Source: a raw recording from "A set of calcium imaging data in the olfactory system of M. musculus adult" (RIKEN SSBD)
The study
Two-photon GCaMP imaging in living adult mice of olfactory sensory neurons and of mitral/tufted cell dendrites in olfactory bulb glomeruli, under controlled nasal airflow. The collection varies airflow rate, odor, odor dilution, and periodic versus continuous airflow; each movie is one trial.

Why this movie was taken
It is one hexylaldehyde trial (1:100, dilution inferred from the file name) in a tracheotomized mouse. The cells are mitral/tufted cells expressing GCaMP3 (brighter when calcium rises); that these are dendrites in glomeruli is inferred. Artificial sniffing is inferred at one cycle per 0.6 s. Stimulus times were not recorded; onset is estimated at about 55 s from sampled trials of the series, and no end time is given. Both panels show the same 509 x 509 µm field. Left: fluorescence, gray. Right: dF/F against the 48-53 s mean (black no change, red +30%, yellow +80%, white +150% or more, blue -25%, cyan -50%). There are 88 frames, 0.429 s apart, covering 39.9 to 77.3 s of an 81 s recording. Frames are 3-frame running means, dF/F is blurred, and motion and bleaching are uncorrected. Sniffs cannot be resolved; flicker or banding may be aliasing.

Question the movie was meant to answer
Does the calcium signal change around odor presentation, and if so where, when and in which direction?

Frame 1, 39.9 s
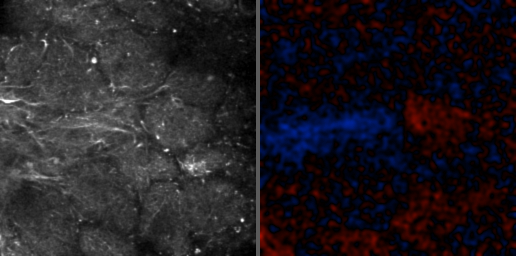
The dendrites filmed here probably belong to mitral and tufted cells, the output neurons of the olfactory bulb. Their GCaMP3-filled tufts form the rounded, finely textured glomeruli, separated by dark borders where unlabelled periglomerular cells and vessels probably lie. Brighter processes, probably dendrites or axons, run in a bundle between several of them. From other work, sensory neurons expressing one odorant receptor type converge on each glomerulus and release glutamate onto these tufts, while local interneurons inhibit both the sensory terminals and the tufts. Calcium therefore reports the balance of excitation and inhibition, and an odor can raise it in some glomeruli and lower it in others. Tracheotomy uncouples breathing from nasal airflow, so artificial sniffing sets when hexylaldehyde reaches the nose.

About 15 s before the estimated odor onset, the network appears to be at rest but not uniform. Relative to 48-53 s, calcium signal is modestly lower across the fibre bundle and its surrounding neuropil, and slightly higher in the glomerulus just beyond the bundle's end and in some glomeruli below it. The boundary of that glomerulus coincides with the change of sign, which suggests local ongoing activity, perhaps airflow-driven. Slow tissue drift or aliased sniff rhythm could also contribute, so these differences mark the background an odor response must exceed.

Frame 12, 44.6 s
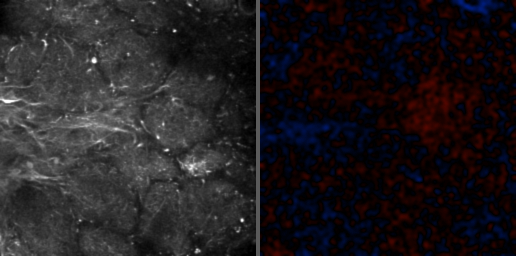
The bulb's output dendrites are still in their pre-odor state, and most of them fluctuate around baseline. The deficit along the fibre bundle at 39.9 s is gone by 40.8 s. The bundle then swings about 4% above baseline at 42.5 and 43.8 s, and partly below it at 42.9 and 44.6 s. The glomerulus beyond its end fades to baseline, dips weakly at 42.5 s and is about 5% up at 44.6 s, at times opposite to the bundle. One partial glomerulus at the upper margin behaves differently: it stays about 4-8% low from 41.6 s on, a slower offset of unknown cause.

Reversals this quick, in tissue that shifts by well under a micrometre, make drift an unlikely cause. Sampling a 0.6 s sniff every 0.429 s would create a false rhythm near 1.5 s, and the bundle follows that spacing closely, so airflow probably drives it. In other work, airflow locks sensory input to the sniff, while projection neurons lock in more varied ways (PMC7378796). Opposite signs at the same moment suggest tufts preferring different sniff phases, but aliasing hides which leads.

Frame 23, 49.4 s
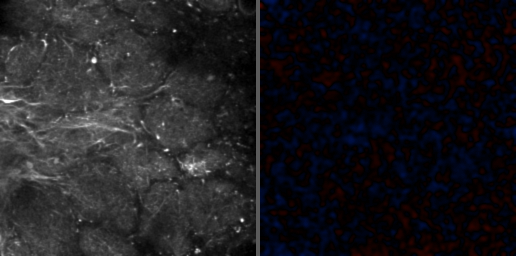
The mitral and tufted dendrites remain in their unstimulated state, with calcium wavering locally but building up nowhere. At 45.5 s calcium is mildly raised across much of the neuropil, most clearly in the brightest, densely tufted glomerulus, which loses that excess by 46.3 s. The fibre bundle dips at 46.3 s, rises at 46.8 s and dips again at 47.6 s, when a glomerulus at the lower margin also falls. The glomerulus beyond the bundle is slightly low at 48.5 s, and by 49.4 s only faint, patchy differences remain.

The bundle keeps cresting about every 1.5 s, the spacing expected if 0.6 s sniffs are aliased, and the brightest tuft swings with it. Airflow therefore probably reaches some tufts strongly at rest and leaves others, such as the upper central and large corner glomeruli, little affected. That selectivity, in tissue that barely moves sideways, argues against brain movement. The apparent calming is not good evidence of lower activity, because 48.5 and 49.4 s fall inside the reference window, which pulls slow differences toward zero. An odor response should instead persist in particular glomeruli.

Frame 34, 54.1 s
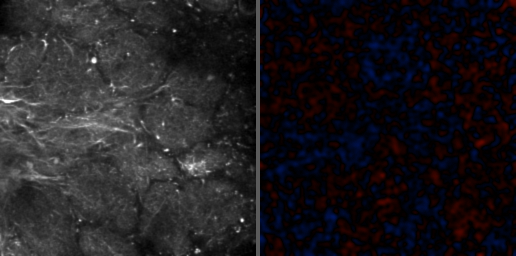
Just before the estimated odor onset, the mitral and tufted dendrites still show no lasting calcium response. Calcium rises mildly along the fibre bundle and in a lower glomerulus near the brightest tuft at 50.2 s. At 50.6 s the bundle dips while the glomerulus beyond it rises about 4%, the same opposition seen at 39.9 s. By 52.4 s the bundle and the lower glomerulus are below baseline, while the glomerulus beyond the bundle is close to it. The upper central glomerulus is raised at 51.9 s but weakly low at 54.1 s, when a lower glomerulus beyond the brightest tuft is slightly raised.

These swings follow glomerular outlines, and the bundle's recur about every 1.5 s, so they probably include real tuft activity driven by airflow, with inputs arriving at different sniff phases and shaped by local inhibition. Aliasing prevents reading their order as a travelling wave. The calming at 49.4 s was momentary, since swings return inside the reference window. The weak pattern at 54.1 s is no larger than earlier fluctuations, so it is not evidence that hexylaldehyde has arrived.

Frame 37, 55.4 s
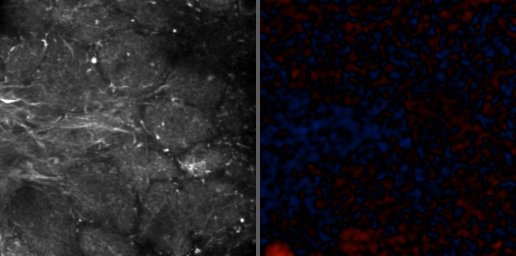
The first sign of hexylaldehyde excitation probably appears in one tuft, at the lower corner on the bundle's side. Its mitral and tufted dendrites rise by about 15%, reaching 20% at most, at 55.4 s, and fill a compact territory, as expected if receptor-matched sensory axons are releasing glamate onto that tuft. Because each frame averages three scans, the rise may belong to a slightly later moment, so its lead over other glomeruli is uncertain.

The oval glomerulus at the lower margin is also raised, but only by about 5% at 54.9 and 55.4 s. It was nearly as high at 53.7 s and in some earlier pre-odor frames, so this is probably ongoing fluctuation rather than an odor response.

The fibre bundle and nearby neuropil fall about 3% below baseline over the same interval. Lateral inhibition could do this, but the dip is no deeper than those before the odor and fits the bundle's ongoing rhythm. Whether the corner tuft's rise persists will test the odor interpretation.

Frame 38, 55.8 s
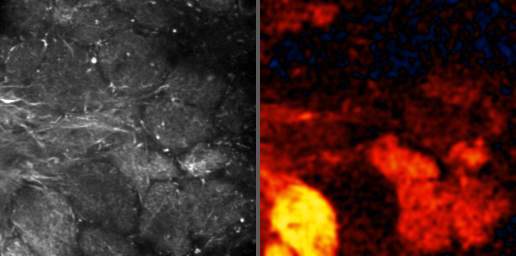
Hexylaldehyde input has now very probably recruited a selective set of glomeruli. In mitral and tufted dendrites, calcium jumps to about +80% across the large glomerulus beside the corner tuft, which was near baseline at 55.4 s. The corner tuft also climbs steeply, to about +65%. Across the field, the brightest tuft and its neighbours rise by roughly 25-35%, and the glomeruli at the upper margin on the bundle's side by 10-15%, while the glomerulus between the two strong groups stays near baseline. Such sharp borders argue against movement and fit receptor-specific glutamate release, probably amplified within each glomerulus by external tufted cells and shared dendritic excitation. Frame averaging probably blunts the true speed.

The oval glomerulus at the lower margin stays only about 5% up while its neighbours surge, so it has not joined the odor response. The fibre bundle turns positive, with its upper strands rising most, which argues against lateral inhibition there at this stage. The upper central glomerulus remains at baseline, and weak dips around it are within earlier flicker.

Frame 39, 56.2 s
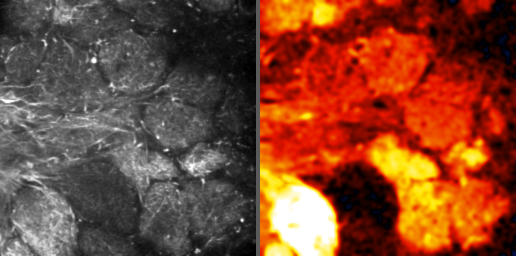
Hexylaldehyde now drives most of the filmed glomeruli, with strength still differing sharply between them. In the large glomerulus beside the corner tuft, mitral and tufted dendrites reach the +150% ceiling of the display, so their true peak is hidden. The brightest tuft and its neighbours climb to roughly +50-90%. The upper central glomerulus and the one beyond the bundle, near baseline at 55.8 s, rise to about +40%, while the upper-margin group on the bundle's side, already stirring at 55.8 s, reaches about +55-75%.

The later glomeruli probably receive weaker or slower receptor input, recruited as odor accumulates over sniffs, although a one-frame lag is uncertain. Starts do not sweep in order across the field, so scanning line by line is not enough to produce them. The fibre bundle also rises, consistent with activity spreading into dendrites or axons, but out-of-focus neuropil may contribute.

The glomerulus between the two strong groups stays near baseline, arguing against a field-wide brightness or focus change. Its receptor may not bind hexylaldehyde, or inhibition may cancel weak excitation; no clear suppression is visible.

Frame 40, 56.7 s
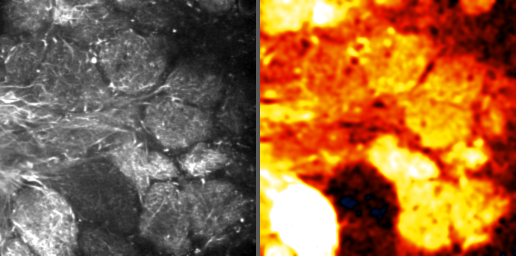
Excitation by hexylaldehyde is still building, and the later-recruited glomeruli are catching up. Mitral and tufted dendrites in the upper central glomerulus and the one beyond the bundle climb from about +40% to +65-70%. The territory between them and a small glomerulus near the far edge also rise. The tufts beside the silent glomerulus gain further, partly exceeding +100%, and part of the upper-margin group now reaches the display ceiling.

This growth fits odor input summing over sniffs, with GCaMP3 integrating calcium from repeated spiking, although frame averaging could spread one fast step into a similar ramp. Fibre bundle calcium rises less and unevenly, along individual processes.

The silent glomerulus stays near baseline, with a few patches slightly below it. These are too small and weak, in dim tissue, to show inhibition. Its sharp border beside strongly active tufts argues that excitation remains glomerulus-specific even as recruitment broadens.

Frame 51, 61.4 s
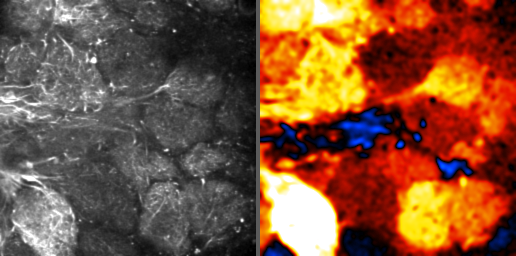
Hexylaldehyde's broad excitation peaks near 57.1 s, then separates into sustained and transient responses. Mitral and tufted dendrites in the large glomerulus by the corner remain at the display ceiling, and the territory beside the upper central glomerulus strengthens to nearly +80%. The glomerulus above the one beyond the bundle also stays at +65-85%, and a process running from it toward the bundle lights up, probably a dendrite or axon of its own cells. The upper central glomerulus instead falls from about +85% to near +10%, most steeply between 57.1 and 58.4 s. The glomerulus beyond the bundle and the brightest tufts decline more gradually.

The corner tuft reverses from strong excitation to slightly below baseline. Calcium falls further, past -10%, in the bundle's lower neuropil and the densest part of the brightest tuft, whose upper part stays excited; the lower-margin glomerulus dips only weakly. This persistence exceeds the earlier flicker, and tissue displacement is too small to explain it. Inhibition by periglomerular and granule cells or loss of tonic input could. Sustained neighbours argue against simple odor removal; receptor adaptation or presynaptic inhibition could end the transient responses. The formerly silent glomerulus rises weakly, perhaps from late input or scattered neuropil signal.

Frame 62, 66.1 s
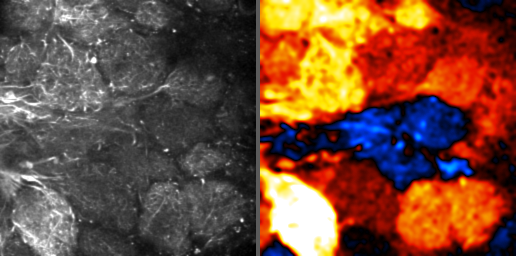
Hexylaldehyde-evoked activity is being redistributed among glomeruli. Mitral and tufted dendrites in the glomerulus beyond the bundle fall steadily from about +20% to -12%, crossing baseline near 64 s. The elongated tuft below it follows about a second later, and both join the bundle's older deficit. GCaMP3 decays with a half-time near 0.2 s in cortical slices (PMC3465963), so this slow fall means spiking is probably waning gradually. The undershoot implies loss of resting activity. The bundle's rhythm of about 1.5 s, probably aliased sniffing, has shrunk from about 2.5% before odor to 0.7%, which favours lost airflow drive there. In other work, suppressed calcium in these cells nearly always accompanied reduced glutamate (PMC8059884), though inhibition remains possible.

The upper central glomerulus recovers to about +25%, so its response was not over. The small glomerulus at the upper margin beyond it nearly doubles, to about +85%. The glomerulus above the one beyond the bundle and the nearer tuft of the lower pair decline but stay excited, while the farther tuft holds near +50%. The large corner glomerulus remains at the display ceiling. These opposite, sharply bordered changes within stable tissue argue against bleaching or movement. Release from inhibition or slow receptor input could drive the late rises.

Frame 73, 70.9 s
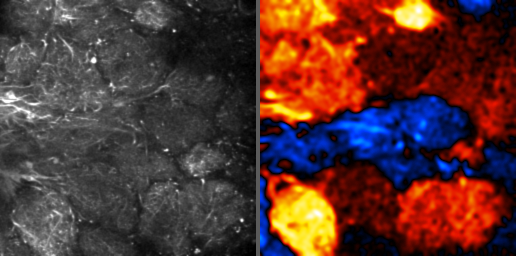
Hexylaldehyde drive probably ends or drops sharply near 67.5 s, because many glomeruli lose calcium together about 12 s after the response began. From 67.4 to 69.1 s, mitral and tufted dendrites of the large corner glomerulus fall from the display ceiling to about +80%, the upper central glomerulus from about +30% to +10%, the densely tufted territory beside it from +80% to +60%, and the bundle's upper strands and an upper-margin territory also drop. Receptor adaptation in separate glomeruli would not readily share this timing; odor offset would, although none was recorded. The corner glomerulus then partly rebounds, to about +95% at 70.4 s.

Some glomeruli move the other way. The farther tuft of the lower pair rises briefly to about +65% near 68 s, and the formerly silent glomerulus to +25%, as their neighbours collapse, perhaps through disinhibition or an off response. The small upper-margin glomerulus climbs to about +120%; in other work, glutamate input to some glomeruli outlasts the odor (PMC8059884). The band below baseline does not recover and extends more continuously along the bundle, suggesting slow inhibition or lost tonic input, not mere GCaMP3 decay.

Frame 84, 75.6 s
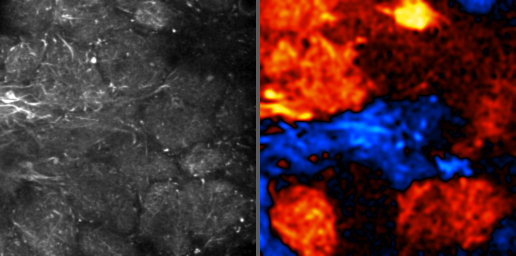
Hexylaldehyde-evoked activity is winding down glomerulus by glomerulus, and one suppressed territory is starting to recover. In the large corner glomerulus, mitral and tufted dendrites fall from about +90% to +35% over nearly 5 s. GCaMP3 decay alone should be faster, so firing is probably tapering as residual drive wanes. The formerly silent glomerulus returns to baseline by about 73.4 s. It had risen while the corner glomerulus beside it was collapsing, so its late signal was probably its own and not light spilling over. The small upper-margin glomerulus falls only to about +97%, and the lower pair by about 10 points.

The glomerulus beyond the bundle climbs from about -14% to -5%, reaching baseline on its outer side, which suggests that inhibition is lifting or tonic input returning there. The bundle-side deficit deepens slightly, so suppression is not ending everywhere at once. The brightest oval tuft is about 27% low in its densest part and about 13% raised in its upper part. The tissue has shifted by less than a micrometre, too little to produce this pairing, so dendrites within one tuft, or two overlapping tufts, probably differ in drive.

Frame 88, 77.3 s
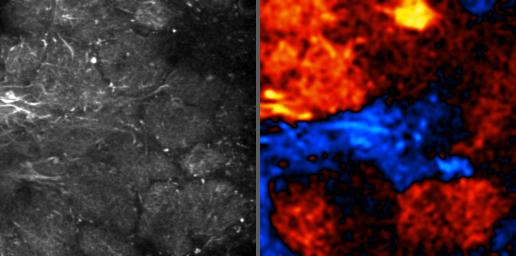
Decay after the hexylaldehyde response is now fastest in the glomerulus that responded most strongly. In the large corner glomerulus, mitral and tufted dendrites fall from about +35% to +18% in under 2 s, while the lower pair end near +15-20%, the bundle-side group near +35-40% and the small upper-margin glomerulus near +85%. Such unequal offsets argue against bleaching or a single field-wide loss of drive. Receptor-specific adaptation or odor clearance, local inhibition and slow dendritic excitation probably set each time course.

The glomerulus beyond the bundle stays a few percent below baseline, with its outer side still at about zero, so its recovery is holding but incomplete. The bundle-side deficit, near -28%, persists about 20 s after the estimated onset. Lasting inhibition or lost tonic input remains plausible; sideways drift is too small to account for it, though a slow change in depth cannot be excluded. Overall, calcium changed in both directions with glomerulus-specific timing and had not returned to baseline by the last frame.

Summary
Each glomerulus is presumed to pool sensory axons carrying one receptor type. Its mitral and tufted dendrites combine that drive with local inhibition, and GCaMP3 reports their calcium. From 39.9 to 54.1 s calcium wavered weakly, with no lasting response; the fibre bundle and some tufts swung about every 1.5 s, the spacing expected from aliased 0.6 s sniffs. Between 55.4 and 56.2 s excitation spread through most glomeruli. The large corner glomerulus passed the display ceiling, while its neighbour stayed near baseline. Broad excitation peaked near 57.1 s, then responses diverged. By 66.1 s the corner glomerulus and upper bundle-side group remained strongly active, but the bundle's lower neuropil and several initially excited glomeruli were below baseline. Many glomeruli then fell together between about 67.4 and 69.6 s, probably because odor delivery ended. Activity afterwards declined at different rates, and neither excitation nor deficit had fully resolved at 77.3 s.

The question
Yes, calcium changes, and the movie shows this clearly; it only partly ties the change to odor. The field is near baseline at 54.1 s, and excitation spans most glomeruli at 56.2 s, with sharp borders around a silent one. At 66.1 s increases persist in the corner, upper and lower glomeruli, while a central band is reduced; both directions remain at 77.3 s. The timing fits the estimated 55 s onset and hexylaldehyde, and the shared fall suggests an offset near 67.5 s, but stimulus times are unrecorded and this is one trial without a clean-air control. Sniff phase cannot be read, and the corner's peak is clipped; the fluorescence panel suggests roughly +250%. Sideways drift stayed below a micrometre and regions at baseline kept their brightness, so neither drift nor field-wide bleaching explains the deficits; a slow depth change is not excluded.

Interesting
1. Excitation turns into suppression in the bundle-end glomerulus, the elongated tuft below it, part of the brightest tuft and the corner tuft. Territories with the strongest 1.5 s rhythm before odor tend to be the ones that later fall below baseline, and the bundle's rhythm fades as it falls. Loss of airflow-driven input therefore looks at least as likely as delayed inhibition, and in other work suppressed calcium usually came with less glutamate (PMC8059884). The reversal is clear, its cause uncertain. Image sensory terminals and mitral/tufted dendrites together, faster than the sniff, with local GABA-A block.

2. Near 67.5 s many glomeruli drop together, yet the small upper-margin glomerulus, weak at 56.2 s, climbs to about +120% by 70.4 s and is still near +85% at 77.3 s. Prolonged dendritic excitation, slow receptor input or release from inhibition could produce this. I am fairly confident of the time course, less of the mechanism. Record valve times and terminal calcium while varying odor duration.

3. One glomerulus stays silent at 56.2 s between strongly active neighbours, then rises weakly to about +15%, and to +25% as the corner glomerulus collapses. Its receptor may barely bind hexylaldehyde, or inhibition may cancel weak input and then lift. The early silence is convincing; the late peak is unlikely to be light from the falling neighbour. Test other aldehydes, higher concentrations and terminal imaging.

